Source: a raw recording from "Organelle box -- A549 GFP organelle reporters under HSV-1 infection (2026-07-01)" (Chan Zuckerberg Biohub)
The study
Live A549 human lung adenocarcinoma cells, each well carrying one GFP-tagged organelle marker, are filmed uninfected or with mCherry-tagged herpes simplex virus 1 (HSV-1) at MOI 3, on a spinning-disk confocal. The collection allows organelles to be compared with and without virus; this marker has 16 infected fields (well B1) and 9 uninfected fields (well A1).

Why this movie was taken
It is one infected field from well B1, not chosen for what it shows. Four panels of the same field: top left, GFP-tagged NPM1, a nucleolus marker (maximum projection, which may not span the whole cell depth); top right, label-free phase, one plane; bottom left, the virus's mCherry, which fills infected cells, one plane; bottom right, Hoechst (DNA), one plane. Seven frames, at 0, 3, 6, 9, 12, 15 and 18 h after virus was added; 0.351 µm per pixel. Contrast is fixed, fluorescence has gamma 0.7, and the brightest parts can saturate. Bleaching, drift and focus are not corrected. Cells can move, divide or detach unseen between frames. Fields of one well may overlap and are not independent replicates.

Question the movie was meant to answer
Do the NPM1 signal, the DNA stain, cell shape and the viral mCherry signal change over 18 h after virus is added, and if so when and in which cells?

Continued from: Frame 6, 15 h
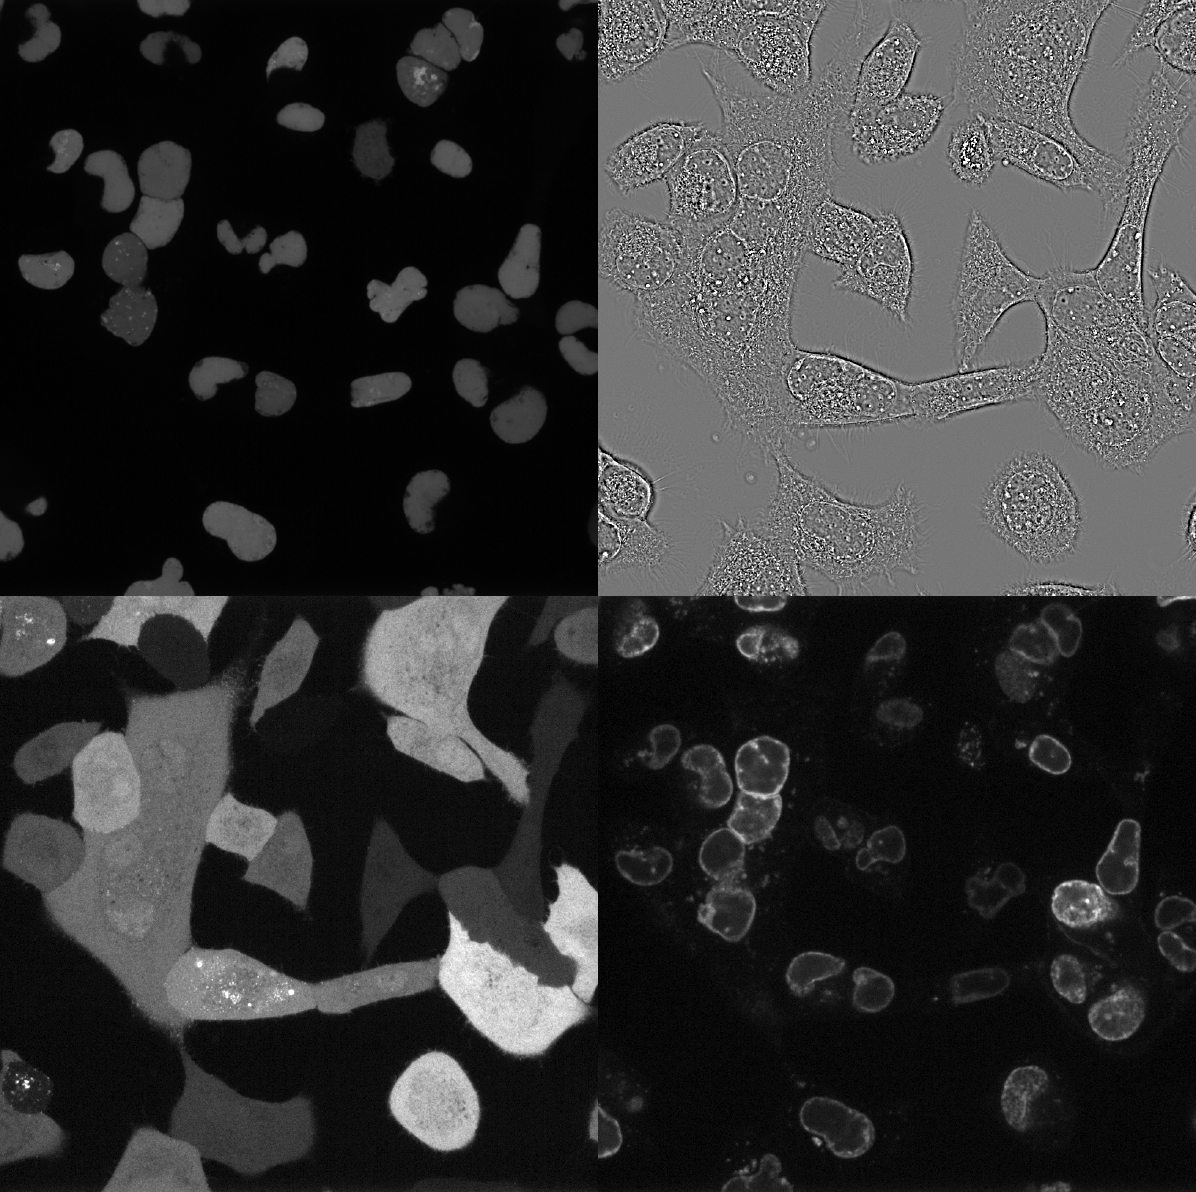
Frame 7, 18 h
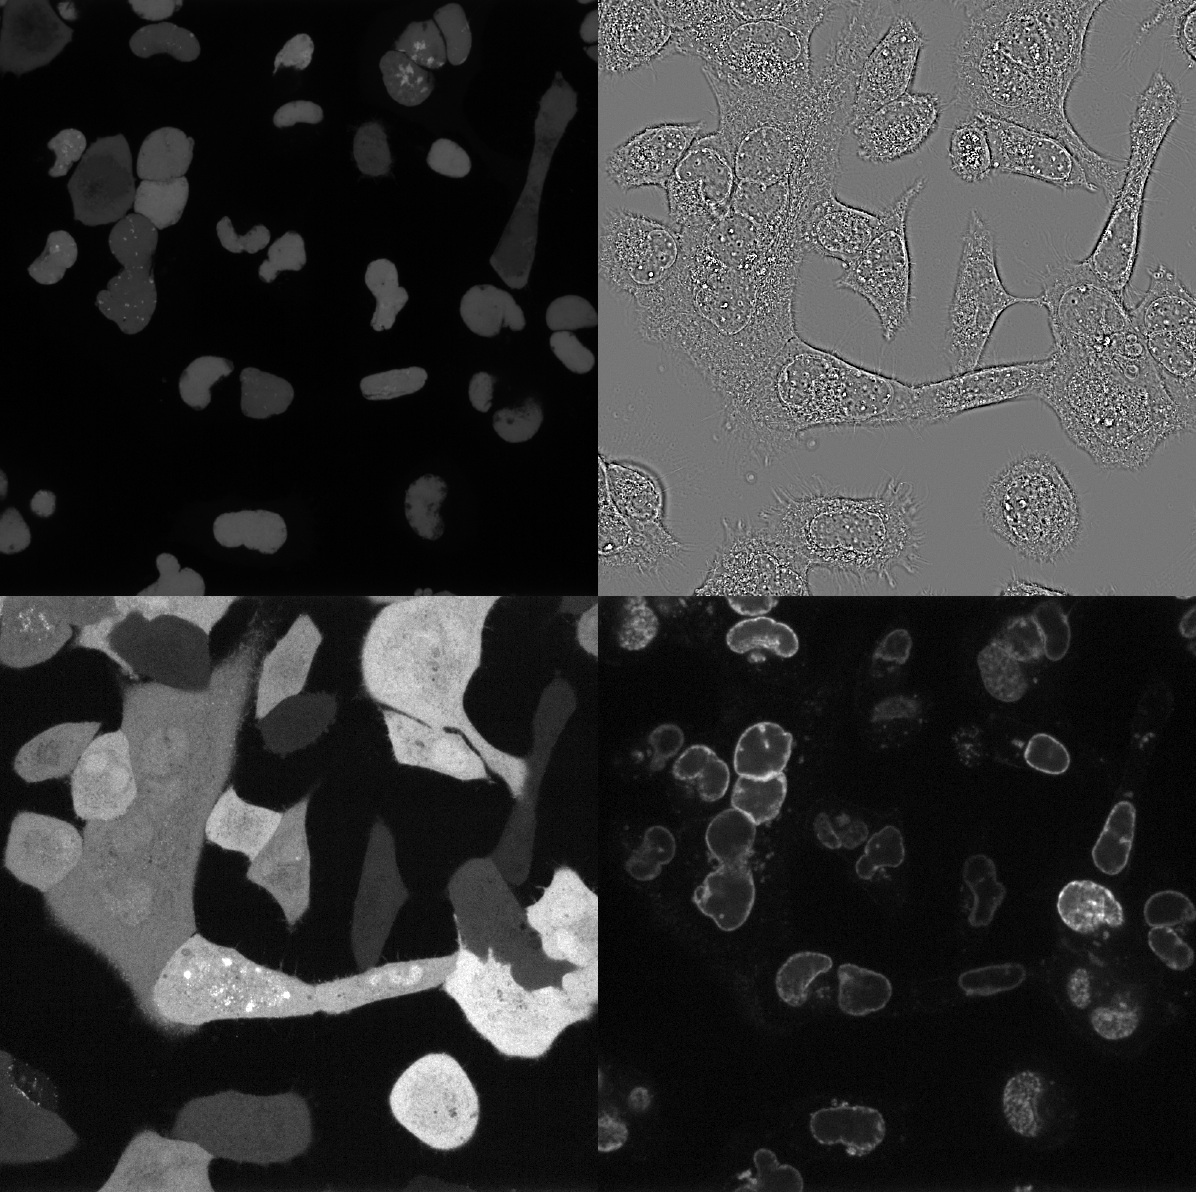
HSV-1-infected cells are now losing nuclear confinement of NPM1. In the bright cell beside the four-nucleus chain, in the slender upper-right cell and in one at the upper left corner, NPM1 was nuclear at 15 h but now fills the whole cell, with the nuclear level down about threefold. A much fainter cytoplasmic haze also appears around the upper-right cluster and the bilobed nucleus. Hoechst still outlines the three nuclei, without the condensed chromosomes of dividing uninfected cells, which argues against mitosis. Probably their envelopes have become leaky; in other cells HSV-1 impairs nuclear pores (PMC6584977), though altered NPM1 transport could contribute. The slender cell's mCherry is weak, so leakage does not simply follow reporter level. Retained mCherry suggests all three plasma membranes hold.

Expression still spreads: an oval cell almost negative at 15 h is now weakly positive, though its NPM1 has been diffuse since at least 6 h, and several neighbours brighten. The brightest cells keep coarse Hoechst clumps, with dark gaps in their NPM1 pool too, favouring real late remodelling over focus alone.

The nuclear chain persists with unequal NPM1. Two upper-right nuclei now show NPM1 bodies. The lower has mottled Hoechst and no rim; the middle one was nearly uniform at 15 h, so its bodies re-formed, came into view or belong to an overlapping nucleus. Nucleolar dispersal is therefore incomplete at 18 h.

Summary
HSV-1 delivers its genome to the nucleus and redirects host transcription, while NPM1 location reports nucleolar state. At 0 h most A549 nuclei held compact NPM1 bodies and intact chromatin, and mCherry was undetectable. By 3 h many nucleoli had fragmented or lost contrast. By 6 h a few cells clearly expressed mCherry and many others had contracted. At 9 h most cells were positive, and Hoechst began forming rims around dark interiors, as expected if unlabelled replication compartments push chromatin outward. Through 12 to 15 h mCherry rose, cells partly re-flattened, rims spread and NPM1 became nearly uniform in most nuclei, while one mCherry region came to hold a chain of four nuclei, probably by fusion. At 18 h NPM1 filled three cells and faintly entered the cytoplasm around two other groups of nuclei, suggesting nuclear leakage. Late starters still brightened, a few nuclei kept NPM1 bodies, and there was no mass detachment.

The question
Yes: all four readouts change, and the changes separate infected from uninfected fields. The median ratio of nucleolar to nucleoplasmic NPM1 falls from about 4.0 at 0 h to 2.7 at 3 h, 1.7 at 9 h and 1.2 from 15 h. Cells contract mainly from 3 to 9 h, with covered area falling from about 83% to 60%, then partly re-spread. mCherry is clear in a few cells at 6 h, in most by 9 h, then climbs unevenly. Hoechst rims appear at 9 h and are widespread by 12 to 15 h. Three uninfected fields filmed alike keep their NPM1 ratio at about 3.3 to 4.7 for 18 h, keep spreading, and show no mCherry and no comparable spread of rims; two more infected fields repeat the early NPM1 loss and contraction. Imaging stress alone is therefore unlikely, although each condition is one well and inoculum effects are not separated from viral gene expression. The link is not cell by cell: NPM1 loss and contraction often precede detectable mCherry, some nuclei had weak contrast at 0 h, and some positive cells keep nucleoli at 18 h. Nucleoplasmic NPM1 falls only 13 to 20% in uninfected fields, so bleaching is modest; three-hour gaps limit tracking.

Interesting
First, NPM1 spreads through three whole cells at 18 h while mCherry is retained and Hoechst still outlines nuclei. Outside nuclei, uninfected cells show NPM1 mainly around division. This could mean nuclear-envelope failure before plasma-membrane failure, though altered NPM1 transport could contribute. Confidence is moderate. Faster imaging with a lamin marker and an inert nuclear protein would separate these, and an egress mutant would test the viral mechanism.

Second, the four-nucleus chain has unequal NPM1 at 12 to 18 h, with two brighter, smooth nuclei and two dimmer, speckled ones. The dim pair probably descends from the giant nucleus, already dimmer than the touching pair at 3 h, so the difference may predate merging and simply fail to equalise. Confidence is moderate for fusion, low for the mechanism. A membrane marker, photobleaching and a fusion-deficient virus would test it.

Third, several of the brightest mCherry cells have coarse Hoechst clumps at 15 to 18 h, whereas weaker cells often keep thin rims. This may be a later stage or a different response. Confidence is low to moderate, given single-plane Hoechst. Z-stacks with ICP8 labelling would tell.

